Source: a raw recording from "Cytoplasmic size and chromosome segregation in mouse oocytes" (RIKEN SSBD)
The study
The authors artificially decrease or increase the cytoplasm of mouse oocytes, film them alongside controls, and ask whether cytoplasmic size affects the acentrosomal spindle and chromosome behaviour in meiosis I.

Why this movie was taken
It is one of many recordings made to compare oocytes of different cytoplasmic size. Whether this oocyte is halved, doubled or a control was not recorded, nor was its stage at the first frame. Left panel: confocal fluorescence, a maximum projection of 11 planes 4 µm apart; green (EGFP) is probably spindle microtubules and magenta (mCherry) probably chromosomes, both inferred because the archive names no markers. Right panel: transmitted light, middle plane only. Field 53 µm, 0.119 µm per pixel; 162 frames about 5.17 min apart, 0 to 831.9 min. The projection hides depth. Images are smoothed (gamma 0.8) with one fixed contrast per channel, so a weak channel may show mostly background; bleaching is uncorrected. Black frames (33) are missing data. Jumps of the whole field are probably microscope re-centring. The recording was not selected for its content and may be uneventful.

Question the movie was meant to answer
How do the spindle and chromosomes behave over time in this oocyte, and does such behaviour depend on cytoplasmic size?

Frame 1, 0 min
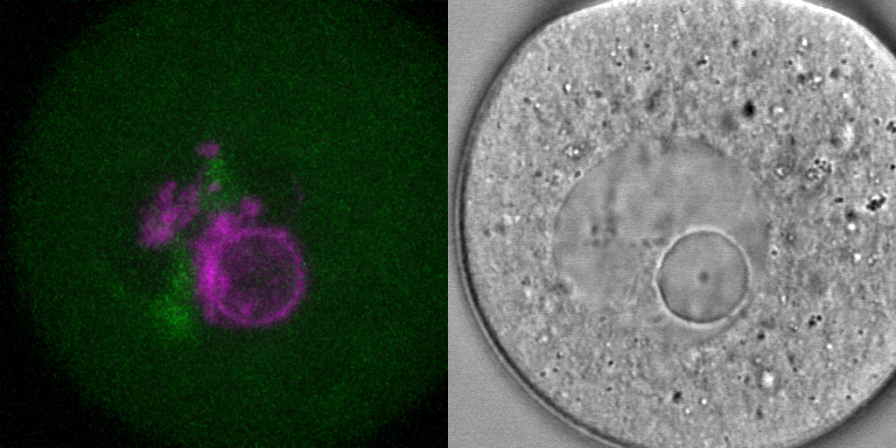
This is a mouse oocyte preparing for meiosis I, in which it must separate paired homologous chromosomes (bivalents) without centrosomes. Fully grown oocytes are known to arrest in prophase with a large nucleus, the germinal vesicle. When CDK1 activates, the envelope breaks down, and many acentriolar microtubule-organising centres plus chromosome-driven nucleation build a microtubule mass that slowly becomes bipolar. Bivalents align, and half are later expelled in a small polar body. The experiment asks whether cytoplasmic volume, which sets the supply of spindle components and dilutes nuclear factors, changes this process.

The oocyte is still at, or just before, nuclear breakdown. A smooth, granule-free germinal vesicle about 26 µm wide holds an intact, roughly 11 µm nucleolus. Chromatin rings the nucleolus, the arrangement typical of transcriptionally silent, maturation-competent oocytes, while separate clumps nearby suggest condensation has begun. Probable microtubules concentrate in two diffuse patches near the nucleus, likely at organising centres; the projection cannot tell whether they lie on or inside it. The nuclear border is blurred on one side, so breakdown may be imminent. The cell spans only about 55–60 µm in this plane, smaller than a typical intact oocyte, so it may be halved, but that is a guess.

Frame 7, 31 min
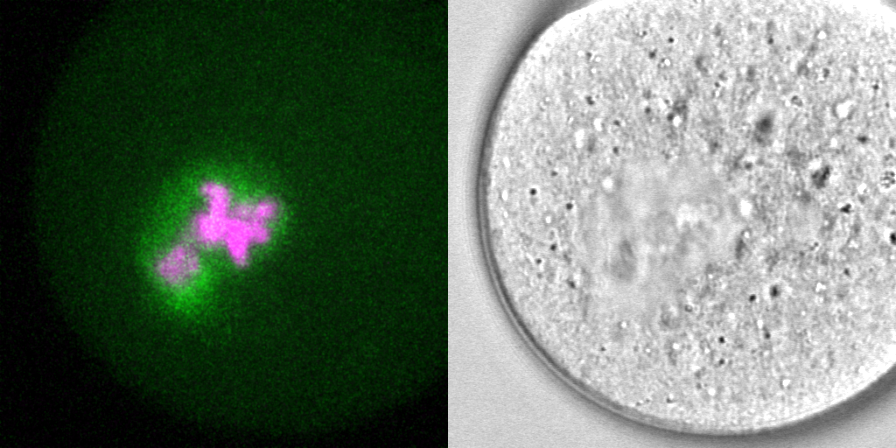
The oocyte has broken down its germinal vesicle and begun building microtubules around the chromosomes, so it has resumed meiosis. By 5 min the nuclear border and nucleolus had vanished from the middle plane. The chromatin ring had shrunk around a much smaller hollow, so the nucleolus was probably dissolving rather than only leaving focus. CDK1 phosphorylation, known to disassemble lamina and nucleolus, is the likely driver. A granule-poor area without a sharp edge persists, suggesting that organelles are only slowly entering the former nuclear space.

The chromatin then compacts into a bright, lobed mass, consistent with condensing, crowded bivalents; a smaller, dimmer cluster remains apart. Probable microtubules stay in two weak patches through 16 min, then by 31 min strengthen into a cloud enclosing both chromatin groups. This delay fits nucleation rising after breakdown, probably through organising centres and chromatin-generated RanGTP. The cloud is densest beside the outlying cluster, but has no clear bipolar axis yet.

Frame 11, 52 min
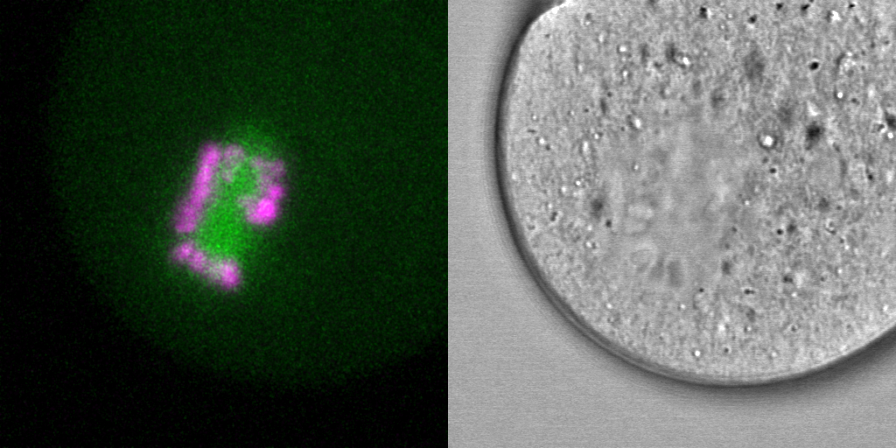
The oocyte is turning its spindle inside out: microtubules now fill a central mass, and chromosomes are spreading over its edge. At 31 min the probable microtubules mainly surrounded a compact chromosome clump. By 36–41 min the clump splits into two arms with a widening gap, and by 52 min microtubules are densest in that gap. The outlying cluster stretches into a bar closing one end, so the chromosomes form an incomplete frame about 12 by 17 µm. This weakens the idea that the cluster was left behind, since the same array now links it to the others.

In other mouse oocytes, chromosomes move to the surface of a microtubule ball and then form a belt, probably through plus-end-directed motors on their arms and lateral microtubule contacts. A similar outward push would explain this gradual opening, although the projection cannot distinguish a shell from a flat ring. There are no evident poles, and most bivalents remain crowded together.

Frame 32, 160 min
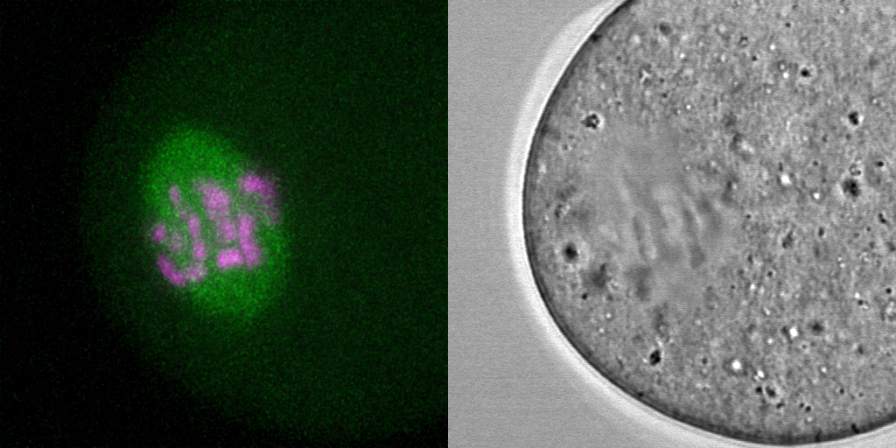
The oocyte has made its spindle bipolar and drawn the bivalents into a broad equatorial belt. By 72 min the crowded chromosomes separate into individual bodies around a widening microtubule mass. By 88 min this mass is an oval about 25 µm long, with some chromosomes overlying its centre, which favours a surface shell over a flat ring. Elongation was fast: apparent length peaks at roughly 27–28 µm around 100–120 min, then eases to about 25 µm by 160 min, through true shortening or tilt. In other mouse oocytes, kinesin-5 and the sorting of organising centres drive this step.

Congression is slower. One bivalent still sits close to a pole from 108 to 119 min; by 124 min both ends are clear, leaving broad, unfocused poles. By 160 min many bivalents are elongated along the spindle axis, suggesting opposing pulls on homologues. They still span roughly 11–13 µm, so this is no tight metaphase plate, and stable kinetochore attachments are known to form late.

After 88 min the spindle centre also shifts from about 20 to 16 µm from the nearest cortex, while the axis turns from oblique to nearly broadside to that surface. Actin-driven migration may be starting, but cell rotation could contribute.

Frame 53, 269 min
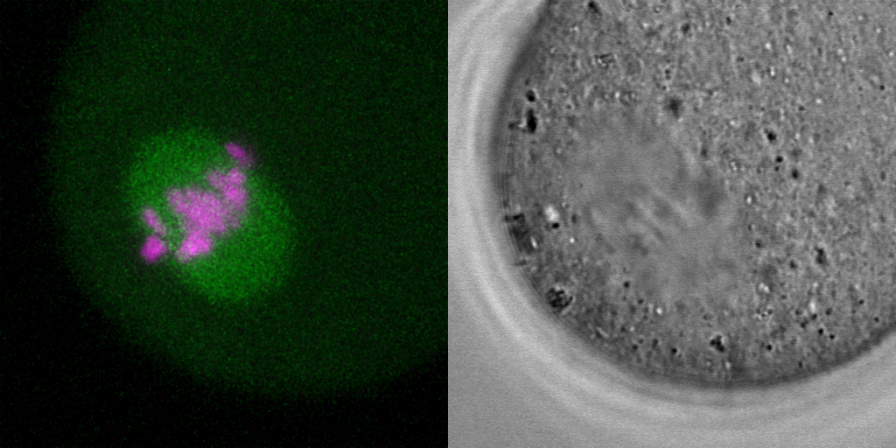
The oocyte is holding a bipolar spindle while its bivalents make repeated corrections toward the equator. By 176 min most chromosomes occupy a narrower belt, but one lies at the spindle flank nearer a pole. By 196 min no such outlier is obvious; at 217 min the belt is broad and scattered, then it tightens again by 233 min. Spindle tilt may exaggerate the broadening, but the spindle does not clearly shorten. The bivalents are probably still exchanging weak attachments, which Aurora B/C is known to destabilise when incorrect.

At 269 min the main mass spans only about 8 µm along the axis, yet several bodies remain at the belt's outer edges, so alignment is better but incomplete. No homologues have separated, as expected about 4.4 h after breakdown. Spindle length stays near 25 µm, with broad poles.

The spindle centre remains roughly 16–18 µm from the cortex, so the earlier approach was not sustained migration. Its axis has turned, but cell rotation could explain that.

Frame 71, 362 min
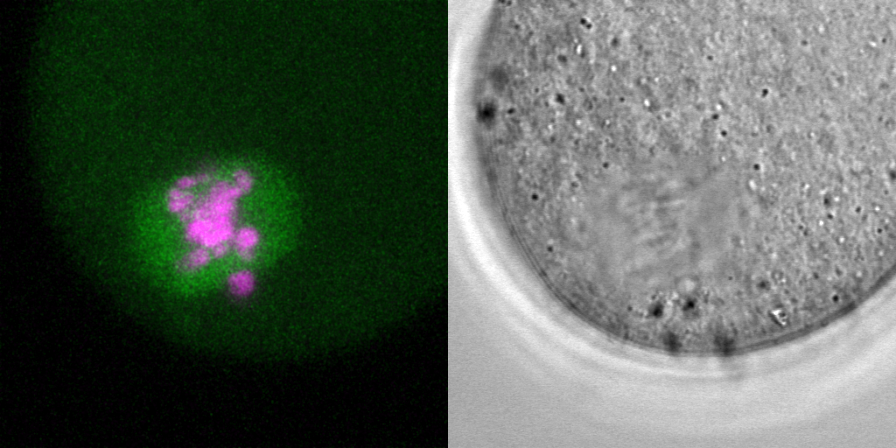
The oocyte remains in meiosis I with its homologues together, and its spindle is turning one pole toward the nearest cortex. At 269 min the spindle lay broadside to that surface; its axis turned gradually, and by 362 min it points obliquely outward. The spindle centre has moved only from about 17 to 14 µm from the cortex, little beyond its earlier range of variation. Pole-first orientation is known to accompany actin-driven migration in mouse oocytes, so this may be its onset, though whole-cell rolling could contribute.

Bivalents hold a belt about 7–8 µm wide from 284 to 315 min. One body lies toward a pole by 331 min, and by 346 min the belt spans about 11 µm. Over the same time the spindle's apparent length falls from about 24 to 20–21 µm while its width stays near 15 µm, as expected if it is tipping in depth. A tilt of about 45° would give that length, and would by itself throw the rim of a 14 µm belt several micrometres toward either pole. The apparent outliers therefore need not be misaligned, although weak, still-exchanging attachments remain possible. Nothing separates into two sets, so anaphase has not begun.

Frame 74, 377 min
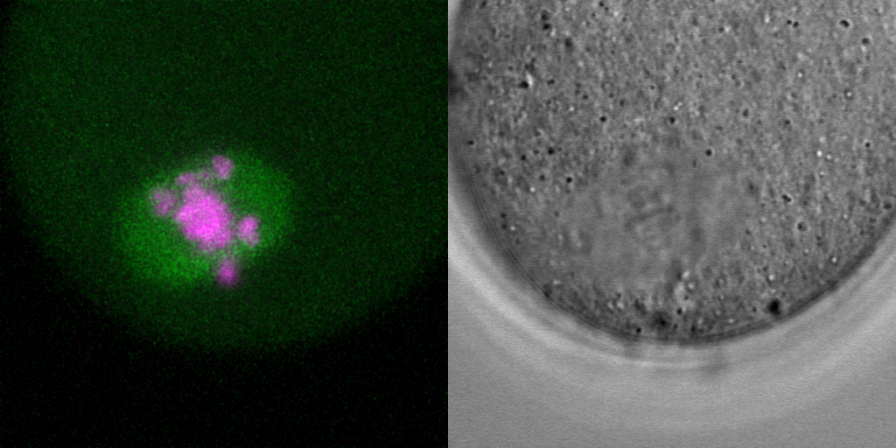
The oocyte remains in meiosis I without a clear change: the spindle is still foreshortened, and its bivalents form a bright central group with a few bodies around it. Two bodies sit on opposite sides of the equator, each about 4–5 µm toward a pole, and another stays at the spindle's margin. The spindle looks about 21–22 µm long and still about 15 µm wide, which fits a tilt in depth of roughly 35°. Such a tilt would pile the middle of the belt into a compact mass and carry opposite parts of its rim about 4 µm toward the two poles, so it can account for most of this arrangement. Slowly corrected attachments could give the same picture and are not excluded. The displaced bodies are too few and too scattered for anaphase.

The spindle centre stays near 14 µm from the cortex once the shift of the whole cell is discounted. Its axis lies, if anything, slightly more broadside to the nearest cortex, which weakens the earlier suggestion that pole-first migration was starting. Small rocking of spindle or cell could explain both turns.

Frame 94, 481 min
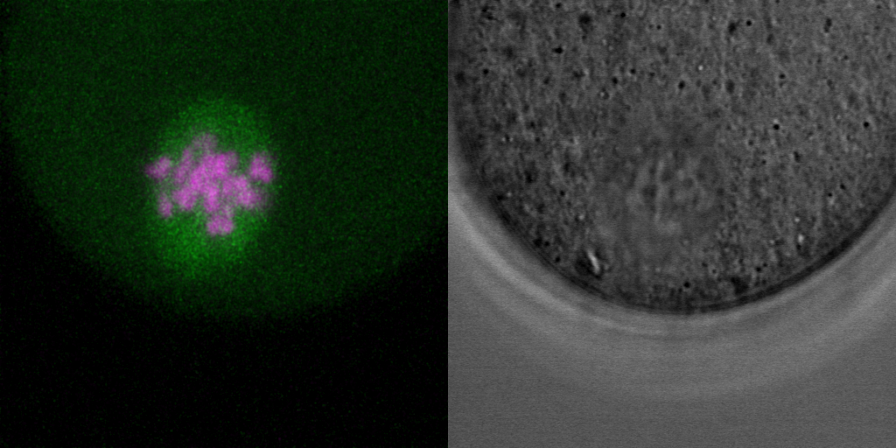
The oocyte is still in meiosis I, and its spindle has probably swung through depth, turning the bivalent belt from edge-on to nearly face-on and partly back. After 393 min the spindle's apparent length shortens, until at 429–444 min it is a rounded body about 15–18 µm across. By 481 min it is again about 22 µm long, with one pole now toward the nearest cortex. A real collapse and rebuilding cannot be excluded, but rotation explains both the rounding and recovery more simply, because the width stays near 15 µm throughout.

The face-on view resolves many separate bodies of similar size, roughly as expected for 20 intact bivalents, without two separating sets. One rounded body stays apart from the rest toward one end of the spindle from 424 to 444 min. At 481 min the chromosomes still span about 12 µm along the elongated axis, so alignment may remain loose, although residual tilt could contribute.

The spindle centre lies between about 11 and 15 µm from the cortex, nearest while the spindle looks face-on and farther again by 481 min, so it has reoriented without sustained migration. Roughly eight hours after breakdown, anaphase has not begun, which is not clearly abnormal.

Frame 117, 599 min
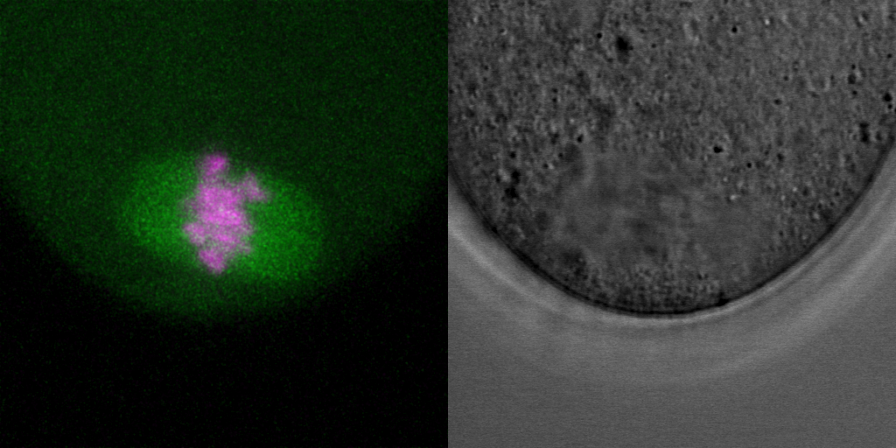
The oocyte is still in meiosis I, with its bivalents again in an edge-on equatorial belt and the spindle turned broadside to the nearest cortex. At 522–527 min the spindle still looks only about 22 µm long; by 552–563 min it has regained its former 25 µm, while its axis swings steadily away from its pole-first pose. This recovery supports rotation over collapse, and tilt probably exaggerated the 12 µm spread at 481 min.

The main belt narrows to about 7–8 µm along the axis and 14 µm across. In transmitted light, streaks parallel to the axis at 522–537 min fit bivalents stretched between the poles. One body still lies off the equator from 558 to 599 min, so an unstable attachment may persist, perhaps sustaining checkpoint signalling.

The spindle centre moves from about 14 to 12 µm from the cortex, too little to establish migration. A granular layer lies between them, while the spindle excludes organelles. About ten hours after breakdown, no homologues have separated; this is late but not clearly abnormal.

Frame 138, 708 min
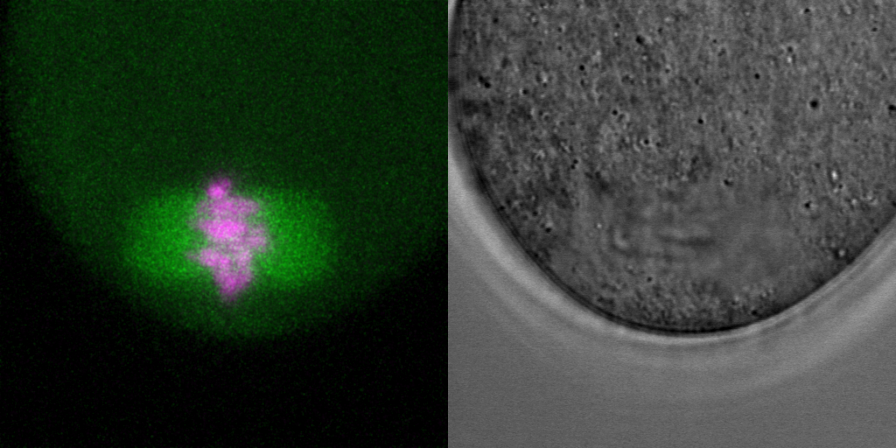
The oocyte is still holding meiosis I at a metaphase-like stage, and it has drawn its last obvious outlier into the bivalent belt. The body that lay off the equator at 599 min does not settle at once: it nearly merges at 615 min, stands clear again on the same side at 630 min, still projects at 641 min, and is indistinguishable from the belt by 646 min. This wavering is consistent with a slow attachment correction, though overlap in depth could hide or reveal it.

Individual bivalents then project toward either pole. From about 656 min, and clearly at 692–698 min, several appear stretched along the spindle axis, their ends reaching about 5 µm from the equator against 4 µm at 615 min, with matching streaks in transmitted light. This is expected when homologues held by chiasmata are pulled in opposite directions. The belt therefore spans about 9–10 µm along the axis, and a rounded body stays at the spindle's margin, so alignment is not perfectly tight.

The spindle keeps its length of about 25 µm and its broad poles. It remains broadside, its centre 11–13 µm from the cortex without a clear trend, so migration has stalled or never started. Nearly 12 hours after breakdown, anaphase is becoming late; persistent checkpoint signalling is one possible cause.

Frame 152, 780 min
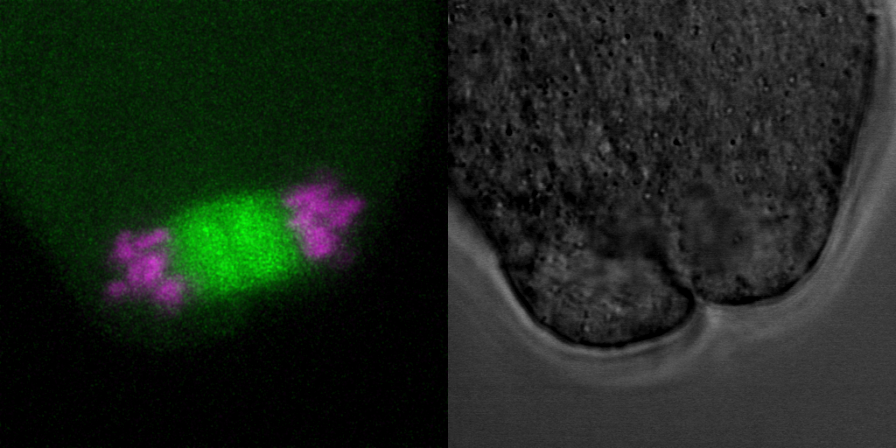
The oocyte has entered anaphase I and started cytokinesis, about 12.7 hours after nuclear breakdown. The bivalents are still together at 760 min; by 770 min two complete-looking sets lie about 10–11 µm apart inside the old spindle outline. APC/C activation and separase cleavage of arm cohesin, the known trigger, have probably released the homologues, so any checkpoint block has been overcome. The sets are about 17 µm apart by 775 min and 21 µm by 780 min, when they span about 30 µm against the earlier 25 µm spindle, so elongation now adds to poleward movement. Bodies trailing one set at 770 min have caught up, leaving no obvious laggard.

The microtubules have reorganised into a dense central spindle between the sets. Opposite its midpoint, the flattened nearby cortex is already notched at 775 min and by 780 min has folded into a one-sided furrow between two bulges, probably through midzone-directed RhoA and actomyosin. The spindle entered anaphase broadside without sustained migration, so the eventual polar body could be unusually large unless the spindle rotates or moves outward now; in other mouse oocytes migration after anaphase onset can make up for a failure before it (PMC6168559).

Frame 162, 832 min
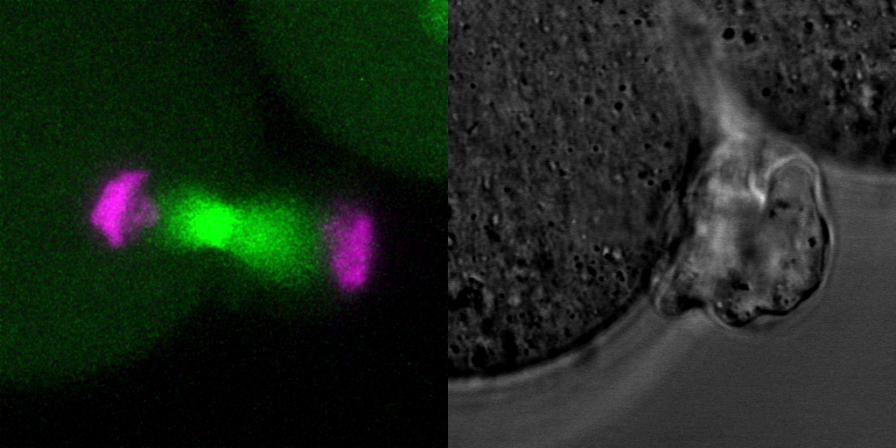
The oocyte turns its anaphase spindle end-on to the surface and buds off a first polar body, with one set of homologues inside it and the other retained. Through 780 min the spindle lay broadside, about 84° from the oocyte's radius. At 785 min the furrow has cut in to the central spindle from one side, the retained set is withdrawing inward and the angle is about 66°; it is about 28° at 796 min and 10° by 801 min. One bulge has then flattened away while the other holds the outer set. Rotation relative to the cell body is therefore directly visible; what drives it, and whether unequal furrowing of the two bulges helps, is not. By 832 min the polar body is about 20 µm wide, roughly 35–40% of the oocyte's diameter, close to ratios reported for intact oocytes (PMC7341875), so an unusually large one is not forming.

The sets separate from about 21 to 27–28 µm by 806 min, then hold; both compact without obvious laggards. The central spindle meanwhile narrows into a slight hourglass, its microtubules densest near the neck. An actomyosin ring is probably bundling them into a midbody, but the persisting bridge means abscission is unproven. The polar body's smooth surface becomes folded, perhaps from cortical contraction.

The oocyte's diameter, about 55–58 µm before division, is compatible with reduced cytoplasm, yet segregation still succeeded, late but apparently evenly.

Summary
A mouse oocyte builds its meiosis I spindle without centrosomes, pulls paired homologues (bivalents) in opposite directions, then expels one set in a polar body. Here the nuclear envelope broke down by about 5 min. Probable microtubules enclosed the compacting chromatin by 31 min, then filled its centre as chromosomes moved to the surface (36–52 min). The spindle was bipolar by 88 min, about 25–28 µm long with broad poles. Congression was slower: a belt formed by 160–176 min, individual bodies lay off it at intervals for hours, and the last obvious outlier merged with it only at about 646 min. The spindle repeatedly turned, in plane and in depth, and from 160 min its centre approached the cortex only from about 16 to 11–12 µm. Homologues separated between 760 and 770 min, probably through APC/C and separase. A one-sided furrow notched the cortex by 775 min, and the spindle turned from broadside to pole-first between 780 and 801 min. By 832 min a polar body about 20 µm wide held one set, still joined by a central-spindle bridge.

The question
The movie answers the first half well and the size dependence not at all. The bipolar spindle formed early and kept roughly its length; apparent shortening (about 300–530 min) is best explained by tilt, because the width did not change. Chromosomes aligned slowly and imperfectly, yet separated late into two compact sets without obvious laggards (770–832 min). Some of the scatter at 346–403 min can be tilt too. About 20 bodies were resolved face-on, but the separated chromosomes could not be counted, so accurate segregation is unproven. The oocyte's diameter, about 57 µm, is what halving the volume of a 70–80 µm oocyte (PMC4728387) would give, but its treatment is unrecorded. Among three other oocytes of the set, one of similar size entered anaphase about 10 h after nuclear breakdown, a larger one at about 7 h, and one holding two nuclei, presumably doubled, had not done so by 832 min; here it took 12.7 h. Four cells of unrecorded treatment show no consistent trend. Testing size dependence requires measured volumes and matched halved, control and doubled oocytes.

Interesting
1. Bivalent straying preceded a late anaphase. Unstable attachments may have sustained checkpoint signalling until the last outlier aligned. I am fairly sure of the outliers at 108–119 and 558–641 min, less so of those seen while the spindle was tilted, and unsure of the link: anaphase came about two hours after the last one merged. Published views differ, since the oocyte checkpoint is said to respond weakly to a few misaligned bivalents (PMC3898714) while another study found one bivalent enough to block exit (PMC3220673). Imaging Mad2 and securin, or inhibiting Mps1, would test it.

2. The spindle entered anaphase broadside and barely migrated, yet the oocyte formed a polar body of ordinary proportions. The cortex first made two bulges around one furrow, then the spindle rotated by about 75° within some 20 min and only one bulge persisted. At least two other oocytes in the set also bulged on both sides of a furrow at anaphase, so this is not peculiar to this cell. Late movement is known to rescue asymmetry in mouse oocytes when earlier migration fails (PMC6168559). The rotation is clear, its driver is not. Faster three-dimensional imaging with an actin label, and inhibition of Arp2/3, formins or myosin II, could separate the candidates.

3. At 832 min the polar body sits in the cleft beside another granular cell, whose own EGFP signal enters the field. Contact might constrain spindle position or extrusion. The neighbour's presence is fairly certain and its influence speculative; another oocyte in the set also touches neighbours, with no zona visible between them, so contact is probably a feature of the culture. Wider fields and comparisons with isolated oocytes would test this.

